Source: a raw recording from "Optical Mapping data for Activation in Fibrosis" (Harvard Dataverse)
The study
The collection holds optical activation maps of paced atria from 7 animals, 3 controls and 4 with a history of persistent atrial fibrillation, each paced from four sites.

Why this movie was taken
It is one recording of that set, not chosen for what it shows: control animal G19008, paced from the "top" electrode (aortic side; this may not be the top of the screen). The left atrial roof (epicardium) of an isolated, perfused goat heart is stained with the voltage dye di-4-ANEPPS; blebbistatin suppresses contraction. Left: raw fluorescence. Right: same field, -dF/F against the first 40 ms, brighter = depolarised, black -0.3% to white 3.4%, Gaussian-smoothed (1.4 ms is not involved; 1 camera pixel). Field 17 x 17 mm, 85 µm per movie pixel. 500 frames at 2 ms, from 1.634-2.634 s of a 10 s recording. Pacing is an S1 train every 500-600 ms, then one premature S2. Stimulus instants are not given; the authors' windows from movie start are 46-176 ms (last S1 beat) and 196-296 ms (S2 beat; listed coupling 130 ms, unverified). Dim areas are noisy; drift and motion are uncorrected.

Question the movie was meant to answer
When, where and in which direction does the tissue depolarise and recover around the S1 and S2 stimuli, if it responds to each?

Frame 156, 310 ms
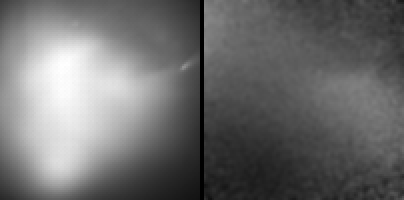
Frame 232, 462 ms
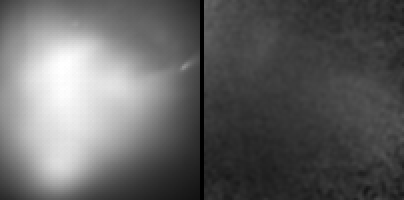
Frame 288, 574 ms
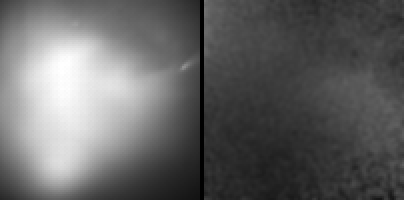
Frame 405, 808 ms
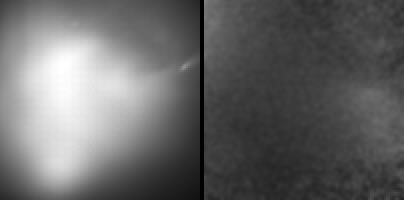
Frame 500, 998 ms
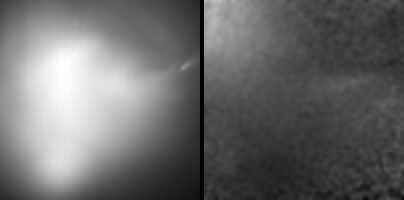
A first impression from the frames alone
Rapid repetitive activity follows a single S2 in a control atrium and lasts to the end of the movie. After S1 and S2 the left margin fires six more times, at about 366, 486, 608, 736, 858 and 978 ms, outside both analysis windows. The kymograph shows all eight fronts. A control animal with no history of persistent fibrillation would be expected to be less prone to this (established expectation). The changing entry site, routes and intervals argue against a train from one electrode, but no stimulus record is available. Re-entry, a focus and further stimuli all remain possible. If this was induced arrhythmia, the recording is a substrate measurement in a nominal control and not merely an S2 map.

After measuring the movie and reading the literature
Fast heart rhythm follows one early beat
In one goat heart with no history of atrial fibrillation, the early paced beat was followed by six more waves about 120 ms apart, all six arriving at the pacing edge instead of leaving it, which fits a rapid rhythm started by that beat although the pacing record was not available.

Not tested: no stimulus log and only 1 s of a 10 s recording, so that no pulse followed S2, and when the rhythm stopped, are inferences or unknown.

Seen: in control heart G19008, six further upper-left action potentials follow S1 and S2, at about 363, 479, 605, 731, 852 and 974 ms. All are in the unprocessed panel with slopes at least 16 times noise, the image shifts by at most 0.06 pixel, and two other movies are silent after their S2-timed beat. The movie has no frame averaging, and neither the baseline division nor the smoothing creates them: the reversal is the same in four smoothing settings. The excerpt does hide the end, and optical blur can mix neighbouring waves.

The decisive measurement is direction at the pacing site. S1 leaves the top edge and S2 lights it almost at once. Six of six extra fronts do the opposite: interior first, edge last, by 3 to 15 ms (the first is marginal at 2 ms frames). The upper-left map correlates with S1 at .74 for S2 and from -.26 to -.66 for all six extra fronts.

Against this, the most regular pixels, period 119.6 ms with 0.5 ms residual, sit at the S1 start site, which a 120 ms pulse train would predict. Those pixels are driven by waves arriving from inside, 2-30 ms after the first activity, and G19003's extra beats include pixels as regular. I therefore give S2-induced unpaced activity 0.85, not more.

The right side follows with delay growing from 13 to about 60 ms. Its missing eighth beat would fall after the movie ends, so I withdraw the claim that it fires independently. Re-entry or focus cannot be told: no closed circuit was seen, and the phase-singularity test had no positive control. Tachycardia or fibrillation cannot be told either.

Rapid extra beats recur in 2 of 5 other movies: control G19009 (two, then stops) and AF-history G19003 (four). G19013 has one late beat; G19011 and G19012 none. This does not support a difference between controls and AF-history hearts.

The source paper, PMC8496790, says a single S2 sometimes led to AF that was shocked, and lists 130 ms for Control 1, top. The nearest opened result, PMC11291310, found AF paroxysms of 10 s or more in 4 of 8 unremodelled goats, with a left atrial cycle of 126 ms. So the event is ordinary in kind; what remains new is its beat-by-beat optical record in one heart.

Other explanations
Continued pulses from the top electrode at about 120 ms: regularity at the pacing site fits; arrival direction in 6 of 6 fronts does not, nor does the protocol. About 6%.
Pulses from another electrode outside the field: not excluded by direction; wandering first sites and the one-S2 protocol argue against. About 4%.
Spontaneous rhythm unrelated to S2: S2 begins 0.85 mm from the S1 site, about 141 ms after S1 at the top edge with a listed coupling of 130 ms; the paper excluded a different case of probable spontaneous AF. About 4%.
Focus with slow conduction, or re-entry partly outside the field: both remain within the main explanation, undecided.
Motion or processing artefact: under 1% for the upper-left fronts; higher, unquantified, for weak late right-side events and the edge-aligned ridge streak.

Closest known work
Nearest: PMC11291310 (opened, passages): acute AF in goats kept in sinus rhythm; paroxysms of 10 s or more in 4 of 8; left atrial cycle 126 +/- 7 ms at termination. Same: goat, no AF remodelling, near-equal cycle. Differs: in vivo contact mapping of termination.
PMC8496790 (opened): likely source; S2-induced AF acknowledged, post-S2 beats not analysed.
PMC13743581 (opened, passages): wild-type goats, burst-induced AF averaging 9 s; no mapping.
PMC8654241 (opened, passages): one S2 gives runs of premature complexes in healthy sheep pulmonary veins; re-entry argued; different species and site.
PMC6072874 (opened, passages): goat AF after 3-4 weeks, changing directions and breakthroughs.
PMC7873360 (opened, passages): normal and short-term-AF goat refractoriness; not an induction study.
PMC4729779 (Angel 2015): not in the open collection, unread lead.
Left as new: only the beat-by-beat optical record of the first six post-S2 beats in one control heart.

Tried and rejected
Retracted from my first version: 'right side does not follow 1:1' (the missing eighth beat falls after movie end); 'ridge 1-2 mm away' from the right sample site (the two sample sites are about 2.8 mm apart; event areas have median nearest distance 1.83 mm, minimum 0.17 mm, a check, so blur may mix them); 'S1-like for two beats' (true whole-field, false upper left); re-entry favoured over focus; upstroke scatter as strong evidence. The scatter is threshold-dependent: frames with over 1% of field active 66% against 31% in G19003, but with over 10% active 20-29% against 23-24%.
Map correlation alone is not proof of an unpaced beat: G19003 front 3 is extra with correlation .94, and G19013's S2 has only .66 and a 3.3 mm S1-S2 first-site shift.
Control versus AF-history difference: not supported; rapid extra beats in 2 of 3 controls (this movie included) and 1 of 3 AF-history hearts, far too few to compare.
Front 4's first site is very scattered, and centre pixels show double upstrokes 44-69 ms apart, compatible with optical mixing across a block line.

